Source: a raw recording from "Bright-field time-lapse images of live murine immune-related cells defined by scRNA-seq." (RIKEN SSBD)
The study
The depositors filmed single live mouse cells, then isolated each with an automated cell picker and profiled it by single-cell RNA sequencing, which gave its type. One set covers three cell lines (T cell, leukemia, hematopoietic progenitor); the other covers primary blood CD4+ T, CD8+ T and B cells. The collection links label-free images to sequencing-defined cell types.

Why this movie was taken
It is one of many such recordings and was not chosen for any event. It shows one cell assigned to the T cell line, imaged in a mixture of the three lines (inferred from the file name). Greyscale bright field, one focal plane, Nikon Ti2-E, 20x objective; brightness is optical contrast and depends on focus, not a reporter. 30 frames, 1 min apart, 0 to 29 min. The field is a 32 x 32 µm crop, enlarged 4x (0.08 µm per pixel as shown; original sampling 0.32 µm), with fixed contrast. The crop appears re-centred on the cell in each frame, so travel across the dish cannot be read. No treatment or control is recorded; medium, temperature and substrate are unknown.

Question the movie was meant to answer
What do the shape, outline and internal texture of this live cell look like over 29 min, and do they change?

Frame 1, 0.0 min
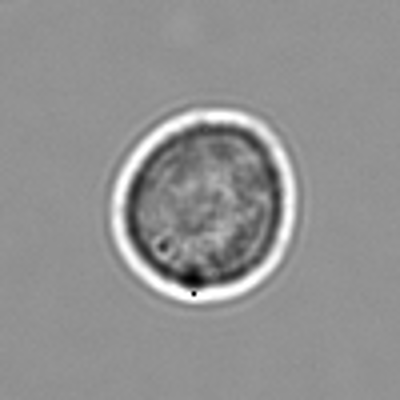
The system is a single mouse T-lineage cell, a cultured line that, if typical, grows in suspension. In lymphoid lines generally, a large nucleus fills most of the cell, leaving a thin shell of cytoplasm with mitochondria, vesicles and lipid droplets. An actin-myosin cortex under the membrane sets the shape: even tension rounds the cell, while local weakening or actin growth would produce blebs, ruffles or a leading edge with a trailing uropod. Ion pumps hold the volume steady. With no stimulus recorded, the movie probes baseline behaviour: whether the cell holds its form, polarises, divides or deteriorates over 29 min.

At the start the cell is rounded and unpolarised, about 12 to 13 µm across, slightly out of round, with no pseudopod, uropod or blebs. Its smooth, continuous, strongly refracting margin suggests an intact membrane under fairly even tension, so it is probably viable, though bright field alone cannot prove that. The interior is finely mottled, and no nuclear envelope or condensed chromosomes can be made out, so cell-cycle stage stays open. A small, dense, ringed body near the periphery is probably a vesicle or lipid droplet. A darker patch lies nearby at the cell edge, perhaps a granule or a small membrane fold; the sharp black dot beside it, within the bright halo, may be pixel overflow rather than structure.

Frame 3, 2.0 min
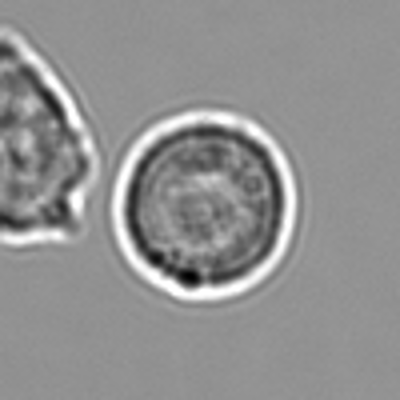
The T-line cell keeps its projected size, and so probably its volume, and rounds up slightly: its earlier oval outline is now nearly circular at about the same width, with no bleb or pseudopod. Even cortical tension would do this, though a small roll of an oval cell would look similar. The dense body inside the margin has probably shifted about 1 µm outward in the first minute, since a dark body now sits against the membrane there, linked by a beaded band to the larger dark patch, which stayed put. That favours local movement of a vesicle or droplet over in-plane rotation, although rolling or focus could contribute. A clearer central zone ringed by granular material hints at a nucleus, but without a definite envelope.

A second cell of unknown type, angular with a ruffled corner, has come within about 3 µm, without visible contact. It shifts roughly 10 µm in a minute relative to our cell, so crawling, drift or our cell's own movement could explain the approach. The black dot has vanished, supporting the pixel-overflow reading.

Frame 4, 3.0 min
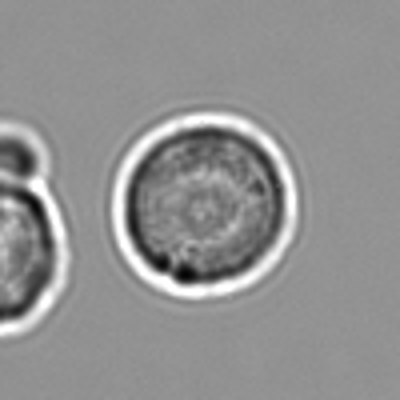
The T-line cell keeps its projected size and rounded form, so its cortical tension and osmotic balance are probably steady. It shows no protrusion toward the neighbour, which is now about 5 µm away, edge to edge, instead of about 3 µm, so there is no sign that the close pass triggered adhesion or polarisation. The two dense bodies at its margin have drawn about 1 µm closer, and the beaded link between them is no longer clear. Local vesicle movement or a folding membrane could do this, as could a slight roll. A small ringed body on the opposite side now looks dark, probably from a change in focal height.

The pale ring around the central mottled zone persists, but it is only 5 to 6 µm across and nearly concentric with the cell, so refraction by a sphere could produce it; the nuclear reading stays weak.

The neighbour is far more dynamic: its ruffled corner is gone, and a smooth, granule-poor lobe now sits beside a rounded body. A large bleb is plausible, though an overlapping cell cannot be excluded.

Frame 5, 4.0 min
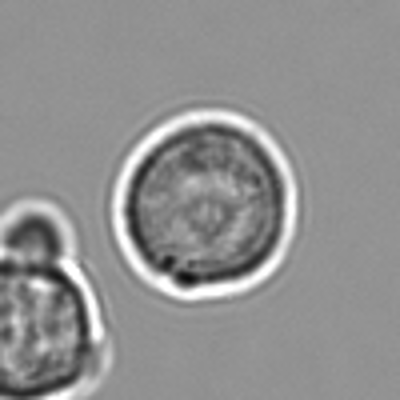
The T-line cell still holds its projected size and rounded form, so cortical tension and osmotic balance are probably unchanged. The only local change is at the two dense bodies. The smaller has separated from the dark margin by up to half a micron, while the larger stays at the edge, where the outline now forms a shallow corner. A small fold in the membrane and cortex, or a vesicle moving just beneath it, would fit; a slight roll or focus shift is not excluded. The pale central ring remains, nearly concentric with the cell, and still cannot be told from refraction.

The neighbour's lobe, about 4 to 5 µm wide, has travelled with its body through a relative shift of 6 to 7 µm. That favours an attached bleb over a chance overlap, though an adhering cell remains possible. A thin, pale bulge has also appeared on the neighbour's flank, probably a second bleb or a thin actin-driven sheet, suggesting an active or locally weakened cortex. The gap remains about 5 µm, and our cell shows no polarisation toward it.

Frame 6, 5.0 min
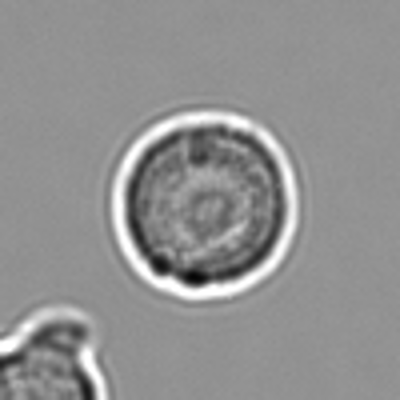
The T-line cell keeps its projected size and rounded form, but its cortex seems to be rearranging at the two dense bodies. These have moved about 1 µm apart, to nearly 3 µm: the smaller has moved out to the margin and the larger along it in the opposite direction. Rigid in-plane rotation cannot produce that; independent vesicle movement or a small membrane fold opening could. The shallow notch now between them favours some membrane involvement, though a roll in depth or focus change remains possible. A diffuse dark area at the opposite side has become more compact, perhaps as a granule or vesicle cluster came into focus.

The neighbour's lobe is lower and broader-based, and the dark border that separated it from the body is broken. This strengthens the bleb reading: its interior probably joins the body's cytoplasm, and the cortex may be pulling it back in. The gap has widened to roughly 7 µm, without any visible polarisation of our cell.

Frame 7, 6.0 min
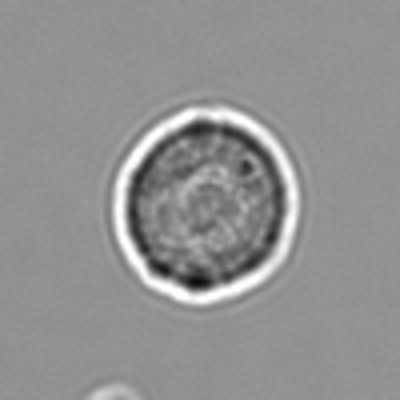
The T-line cell has begun to lose its even roundness, suggesting that cortical tension now varies around its margin. It has lengthened by 0.6 to 0.9 µm along one axis with little change in width, and blunt corners have formed beside the smaller marginal body, at the larger one and at the opposite pole, where the rim also has a faint indentation. Local actin remodelling or shallow membrane folding could do this, as could a roll of an irregular cell. No definite bleb or pseudopod has formed.

The two marginal bodies keep their roughly 3 µm spacing, so their separation has paused. The opposite dark cluster is no longer distinct where it lay, and the margin beside it is thickened, so it has either moved out to the edge or left focus. A compact dark body on the flank lies only about 1.3 µm from the small ringed body present there since 2 min, so it is probably that same vesicle or droplet, shifted or sharpened by focus.

The neighbour is now about 9 µm away and mostly out of view, so whether its bleb retracted remains unknown.

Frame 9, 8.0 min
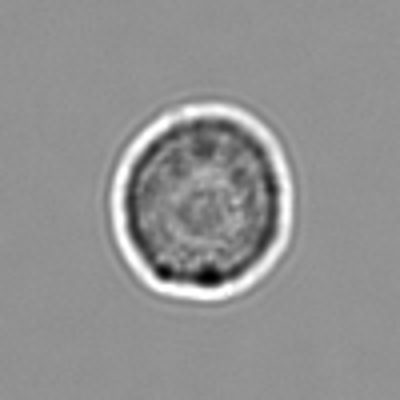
The T-line cell shifts its unevenness rather than losing it, as a tense, elastic actin-myosin cortex would do if local deformations were brief. The blunt corner and indentation at the pole opposite the two marginal bodies had rounded out by 7 min, and the notch between the bodies is now a flat facet flanked by a blunt corner at each body. The cell is now at its most oval so far, over 1 µm longer than wide, but without a bleb or pseudopod, so this is mild elongation rather than a front and rear. A roll of an oval cell would look similar.

The smaller marginal body appeared about half a micron inside the edge at 7 min, with tiny ringed bodies beside it, then lay at the margin again by 8 min. The larger stayed at the edge, about 3.5 µm away. Vesicle jostling beneath a shallow fold would fit, as would a small roll.

A diffuse dark patch is back about where the cluster was lost, while the compact body on the flank has faded. Both changes are easier to explain by focal height than by transport. The neighbour has left the field.

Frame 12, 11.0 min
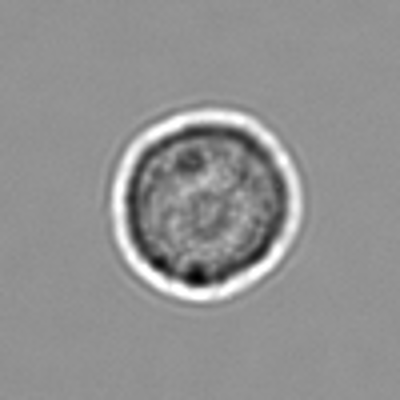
The T-line cell cortex keeps remodelling, but without settling on one direction, so polarisation still has not begun. A blunt corner formed at the pole opposite the marginal bodies at 9 min. By 10 min that pole had rounded off and another corner stood on the flank, rising a little under half a micron above an even curve. This too had largely flattened by 11 min, leaving the cell about as wide as long. Brief local actin pushing or uneven myosin tension, then elastic recoil, would fit; a quarter-turn in plane would not, because the marginal bodies stayed at their own pole.

Those bodies closed from nearly 4 µm to about 2.5 µm at 10 min, mainly because the larger slid toward the smaller, then reopened to over 3 µm. This back-and-forth suits a flexing fold or tethered vesicles, though slight rolling remains possible. The diffuse patch opposite now looks like a ringed body, about 2 µm across, perhaps a vesicle or granule cluster entering focus.

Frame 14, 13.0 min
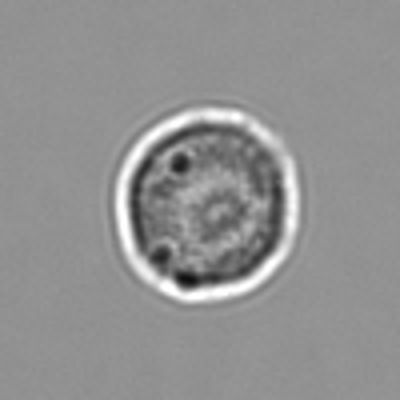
The T-line cell's cortex is still flexing locally without committing to a front and rear. At 12 min one flank carried a shallow notch between a blunt corner and a low bulge. By 13 min these had given way to a flatter facet where the bright edge is fainter and the dark margin less distinct, as if the membrane and cortex there were locally thinner or tilted. The cell also became a little more oval, a few tenths of a micron narrower and slightly longer. Brief uneven myosin tension or a local weakening of the cortex would fit, as would a slight roll. No pseudopod or distinct bleb has formed.

The diffuse body opposite the marginal pair shifted over 1 µm, then partly back, becoming a compact, dark, bright-ringed sphere just over 1 µm wide. That favours a single vesicle or lipid droplet over the granule cluster suggested earlier. The smaller marginal body also now lies inside the edge with a bright ring, while the larger stays at the edge and their spacing remains about 3 µm. Interior texture changed sharply from 11 to 12 min and both ringed bodies later sharpened together, so a small roll or focus change probably contributes alongside any vesicle movement.

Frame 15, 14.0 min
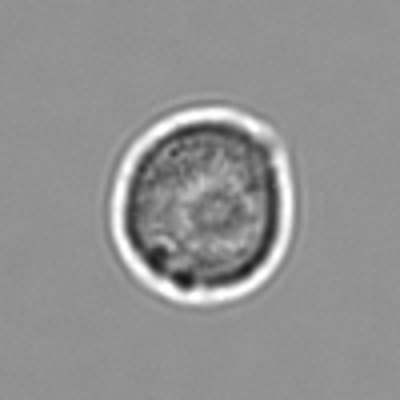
The T-line cell cortex has shifted its local unevenness again, while overall size holds and the outline stays mildly oval. The blunt corner beyond the larger marginal body has smoothed, and the facet on the opposite flank now carries a low corner, about half a micron high. The bright edge there, already faint a minute ago, is fainter still, and a thin dark line runs inside it. A small pocket of membrane lifting from the cortex, an incipient bleb, could look like this, as could a shallow fold; in T cells, weakening the actin cortex is enough to provoke blebs (PMC7028084). It is too small to call a protrusion.

The sharp vesicle or droplet far from the marginal pair is gone, leaving only a speck under half a micron wide about 1 µm from its former place. It has probably moved out of focus; fusion or loss cannot be excluded. The marginal pair stays sharp at its roughly 3 µm spacing, which argues against a uniform focus shift and favours local vesicle movement or a tilt. The smaller body now merges with the dark margin.

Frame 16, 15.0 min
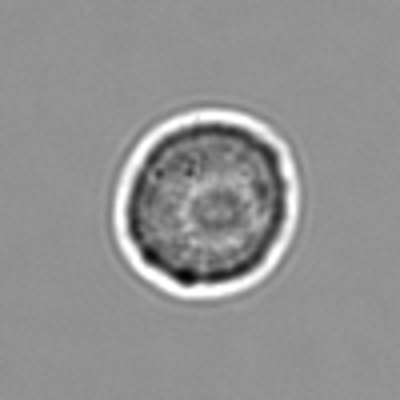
The T-line cell appears to have restored an even margin where its cortex looked locally weak. The low corner on the flank persists, but its faded bright edge is again strong, the thin line inside it is gone, and the dark margin now runs around it without a gap. An incipient bleb rebuilding actin beneath lifted membrane would look like this, and so would a fold brought into focus by a small tilt. The lack of growth does not decide between them: blebs in other cells retract over 1 to 2 min (PMC4632591), about the spacing of these observations. Overall size is steady, with no front or rear.

The marginal pair has spread from under 3 µm to just over 3 µm, mainly because the smaller body moved outward and flattened into the edge, losing its inner bright arc. A continuous dark facet now joins the two, again favouring a flexing fold or vesicles held at the cortex.

Elsewhere, two specks under half a micron wide lie about 2.5 µm apart, near where one was seen. They are probably small vesicles or granules, but neither can be identified as the lost sphere.

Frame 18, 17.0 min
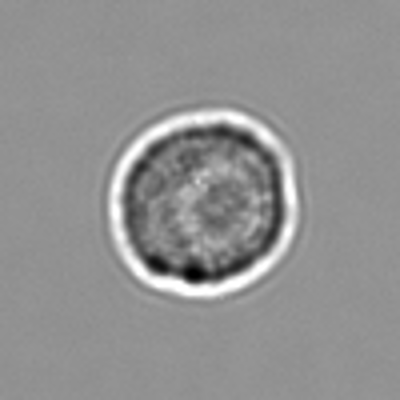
The T-line cell's cortex keeps deforming locally, at one site after another. The low flank corner flattens by 16 min, leaving only gentle undulations toward the pole opposite the marginal pair, and by 17 min a distinct corner stands about 4 µm around the margin from it, where a weaker one already lay at 15 min. That looks more like separate sites flexing in turn than one deformation travelling, though a fast cortical wave could be missed between observations and a tilt would look alike. Cell size holds, without a pseudopod or clear bleb.

The marginal pair shifted under 1 µm around the edge, roughly an 8° turn, too little for slight in-plane rotation to account for the new corner. Nor did the pair move as one: the smaller body closed to just over 2 µm from the larger, then the larger slid away to restore about 3 µm. Their facet rounded out, then became a shallow indentation, again fitting a flexing fold.

The two specks have blurred, leaving a faint oval and a diffuse patch nearby. Small vesicles leaving focus are likelier than fusion or swelling.

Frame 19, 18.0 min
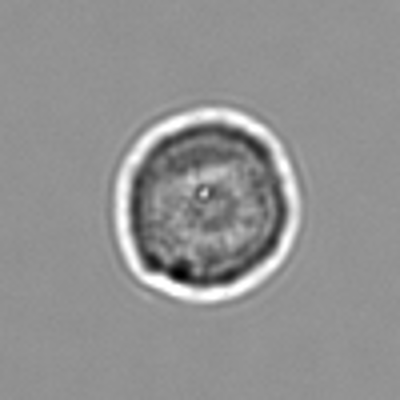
The T-line cell's contents have shifted in depth while its cortex keeps flexing. A body about 1.3 µm across, with a bright core and dark ring, now appears near the cell centre, about 1 µm from a faint speck at 17 min. It is probably a vesicle or lipid droplet entering focus, since it sharpened within a minute while texture changed across much of the interior; a small roll would do the same. It could be the sphere lost at 14 min, but the track is broken, and its central position does not show whether it lies above, below or inside the nucleus.

The marginal pair has closed from about 3 to 2 µm, mostly because one body slid toward the other, while the dent between them persists, again fitting a flexing fold. The cell's longest diameter is unchanged, but one flank is flatter, ending at a blunt corner. That corner stands close to where one lay at 14 to 15 min, so the same stretch of cortex may be flexing repeatedly. No pseudopod or bleb has formed.

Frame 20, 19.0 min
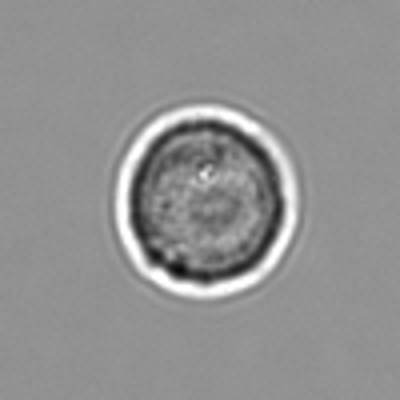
The T-line cell has regained a more even, rounded margin, as an elastic actin-myosin cortex would do once local tension relaxes. The flat facet and blunt flank corner of 18 min have rounded out with little change in size. Only two tiny nubs remain on the rim, too small to call blebs, so the cortex is still flexing without building a front or rear.

The bright-cored vesicle or droplet has moved about 1.2 µm, relative to the cell, away from the marginal pair. Its ring is now uneven, with small dark specks beside it, either from defocus or from neighbouring vesicles. Motor transport with pauses or confined jostling could produce this displacement. So could a roll of roughly 10° if the body lies near the upper or lower surface, since this would move the marginal bodies mainly in depth.

The marginal pair has stopped closing at about 2 µm, and the dent between them persists while the rest of the outline smooths. That suggests a longer-lived local fold or attachment.

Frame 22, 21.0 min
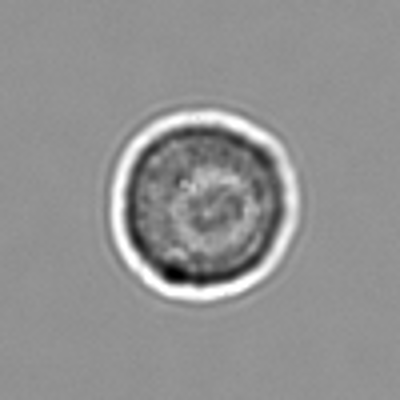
The T-line cell is still rearranging its cortex, with no net size change or polarity. The dent between the marginal bodies persisted at 20 min, then flattened by 21 min; one body faded into the rim while the other stayed put as a dense patch nearly 2 µm long. Merging beneath an unfolding membrane, or one body tilting out of focus, would fit. My suggestion of a longer-lived fold or attachment is therefore weakened. Meanwhile the opposite flank formed a facet, then a shallow indentation ending in a blunt corner.

The bright-cored vesicle or droplet moved about 1 µm outward, then about 1.4 µm partly back inward and around the cell, dimming as it went. With the larger marginal body fixed, in-plane rotation cannot explain this; confined jostling, reversing motor transport or a rocking roll could.

A central mottled zone, ringed by a paler band about 7 µm across and set slightly off-centre, is clearer. Being off-centre cautiously revives a nuclear reading, but no envelope is resolved and refraction remains possible.

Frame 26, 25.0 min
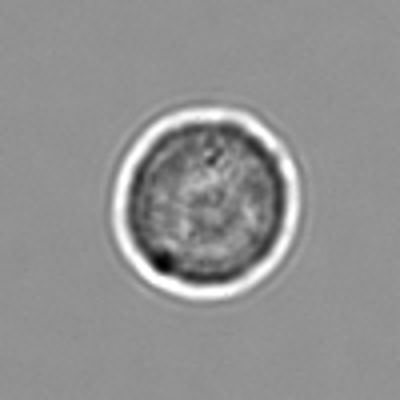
The T-line cell keeps its projected size and adopts no front or rear, while its cortex makes another brief deformation that relaxes. One flank sharpens into a corner about half a micron high at 24 min, with its bright edge locally dimmed, then largely flattens and brightens again by 25 min. This is nearly the same stretch of margin that paled at 13 to 14 min, so a locally weaker cortex may yield there repeatedly. Local actin pushing or uneven myosin tension followed by elastic recoil would also fit, and a tilt could mimic it.

Only one dense marginal body remains visible, and it looks larger than either of the former pair, so the partner has merged with it, overlaps it or has left focus. The survivor holds its place until 24 min, then slides about 1.5 µm around the margin within a minute, and the shallow dents beside it smooth out. Small dark-cored bodies, probably vesicles or droplets, sharpen on the opposite side by 24 min. The clearest then moves roughly 0.6 µm, partly in the same rotational sense, so a small whole-cell turn may contribute. Whether it is the earlier bright-cored body is uncertain.

The pale central ring is fainter than at 21 min but still present, so it neither supports nor excludes a nucleus.

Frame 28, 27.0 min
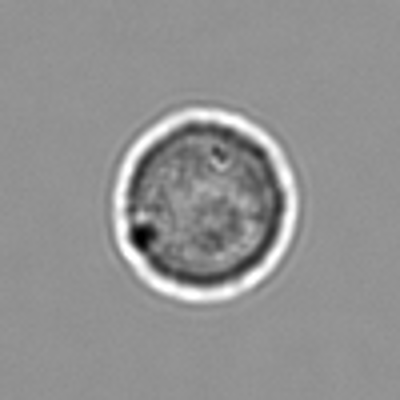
The T-line cell moves its dense marginal body along the cell edge while much of its interior changes appearance, so the cell has probably rolled. The body barely shifts up to 26 min, then travels about 2.5 µm around the margin by 27 min, close to half a radian. In that minute the mottled texture changes more than in almost any other, even near the centre. The dark-cored vesicle or droplet across the cell moves less than about half a micron, so a simple in-plane turn cannot explain this step. A turn of about 40° around a tilted axis passing near that vesicle could, if the vesicle lies well above or below the focal plane. A vesicle pulled along cortical actin, or a membrane fold sliding with cortical flow, would also fit. A shallow dent now lies beside the body, again linking it to the cortex.

Elsewhere, the opposite flank flattens and slightly indents at 26 min between blunt corners, then largely rounds out by 27 min, again consistent with brief uneven tension and elastic recoil. Projected size holds, and no bleb, pseudopod or polarity forms. Concentric arcs near the margin appear and fade within a minute, so they are more likely refraction than structure.

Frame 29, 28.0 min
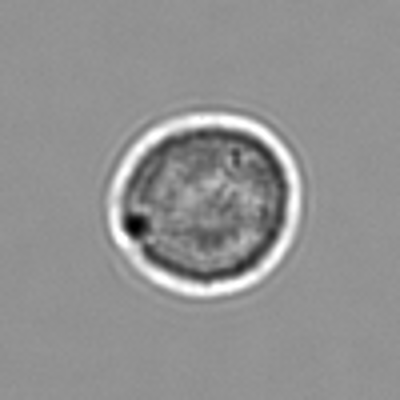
The T-line cell redistributes its shape at nearly constant projected area, showing that its outline stays deformable without building a front. It swaps from slightly longer on one axis to about 1 µm longer across it, while its area changes by only a percent or so. Part of the extra length is a low, broad bulge of about half a micron at and just beyond the marginal body. Shifting myosin tension around the cell would do this, and so would a roll of an irregular cell, but the modest in-plane turn of its contents is too small to swing the long axis by nearly 90°.

The dense marginal body moves about 1 µm around the edge, roughly 9°, and looks rounder. The dark-cored vesicle across the cell moves about 1.2 µm, roughly 15°, in the same rotational sense, so, unlike in the last step, a small in-plane turn probably contributes, with local movement or a roll accounting for the difference.

Beside the marginal body, the dark margin is broken for about 1 µm at a shallow notch. A fold or locally loosened cortex would fit, though refraction by the body could mimic it; the neighbouring bulge is too low and broad to call a bleb.

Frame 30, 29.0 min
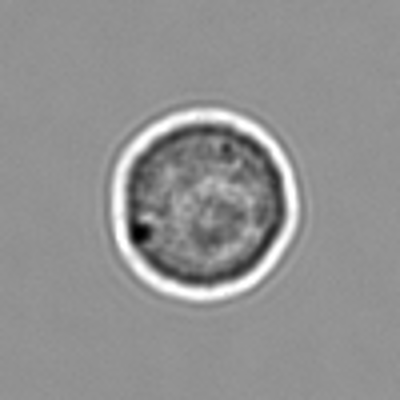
The T-line cell ends the recording much as it began: rounded, similar in size and unpolarised, while its cortex keeps flexing. It loses last minute's elongation and is nearly as long as wide, yet one flank flattens and the opposite one sharpens into a low, blunt corner. Uneven myosin tension with elastic recoil would fit, as would a roll.

The contents turn back as the shape relaxes. The marginal body reverses by about 0.7 µm (6 to 7°) and the dark-cored vesicle by nearly 1 µm (about 10°), both opposite to the previous minute. A small whole-cell turn in reverse probably contributes, plus local movement or tilt; motor transport in one fixed direction would not do this. Beside the marginal body, the dark margin is continuous again and the notch has become a facet. The break was therefore probably a brief fold or refraction, and any loosened cortex has not ballooned.

The pale ring, about 6 µm across around a mottled zone, is clear again and lies about 1.5 µm off-centre. Such an offset suits a nucleus better than refraction by a centred sphere, but no envelope is resolved. Over 29 min our cell shows no division, sustained blebbing or clear deterioration.

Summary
This T-lineage cell behaves like a tense, elastic shell: probably an actin-myosin cortex rounds it, while local tension changes or small rolls alter its outline. It stays about 13 µm across, with projected area within about 4% of its mean, suggesting but not proving constant volume. The margin goes from smooth (2 to 3 min) to cornered (6 min), and the cell is mildly oval by 8 min. Later corners, facets and notches usually fade within minutes. One flank flexes repeatedly: its rim pales at 13 to 14 min, recovers by 15 min, and pales again at 24 min before recovering by 25 min. Elongation at 28 min relaxes by 29 min.

Two dense bodies beneath the margin separate to about 3 µm by 5 min, approach and part repeatedly, then only one remains visible from about 21 min. It slides roughly 5 µm along the edge between 24 and 28 min, then steps back slightly by 29 min. Deeper vesicles or droplets come and go, largely with focus or rolling. A second cell, probably blebbing, is in view from 1 to 6 min and comes within about 3 µm at 2 min, without visible response from ours.

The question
The live cell is rounded and unpolarised, with a smooth to slightly faceted, refracting margin, a mottled interior and a few dense peripheral bodies. Overall form and size persist; outline and internal positions change continually on a scale of minutes. The movie answers this clearly for gross shape (0, 14 and 29 min) and for small outline changes (6 to 8 and 13 to 15 min). It answers only partly for internal texture, because one focal plane cannot separate transport from rolling, and no nucleus is established (21, 25 and 29 min). This quietness is not a fixed mark of the line: another T-line cell in the collection throws out broad sheets and a long tail within its 29 min, and a third becomes lobed. Bright field cannot prove viability.

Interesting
1. The surviving marginal body slides after a long, more confined phase, moving about 2.5 µm at 26 to 27 min while a vesicle across the cell barely shifts. The interior texture changes sharply in the same minute, so a whole-cell roll about a tilted axis is at least as likely as cortical flow or motor transport; the body and vesicle also turn back together at 28 to 29 min. Confidence is high for the displacement, low for independent movement or mechanism. Lipid and membrane dyes with fast z-stacks, then actin, myosin or microtubule inhibitors, would test this.

2. Corners form and relax without a pseudopod, and one flank pales and recovers twice (13 to 15 and 24 to 25 min). A small bleb cycle could do this, since blebs in other cells retract in 1 to 2 min (PMC4632591), as could folds or tilt. Confidence is fairly high for transient deformation, low for blebs; a travelling wave is not supported. Fluorescent membrane, actin and myosin, imaged every few seconds in 3D, would decide.

3. A pale ring, 5 to 6 µm across, surrounds a mottled central zone in varying strength for most of the movie, clearest at 21 min. It is nearly centred early, about 1 µm off-centre from 12 to 23 min and about 1.5 µm by 27 to 29 min, when its direction has turned about 30° in the same sense as the marginal body. Another T-line cell shows a similar off-centre ring. It may be the nucleus, or refraction. Confidence is low to moderate; a live DNA dye with a focus series would decide.

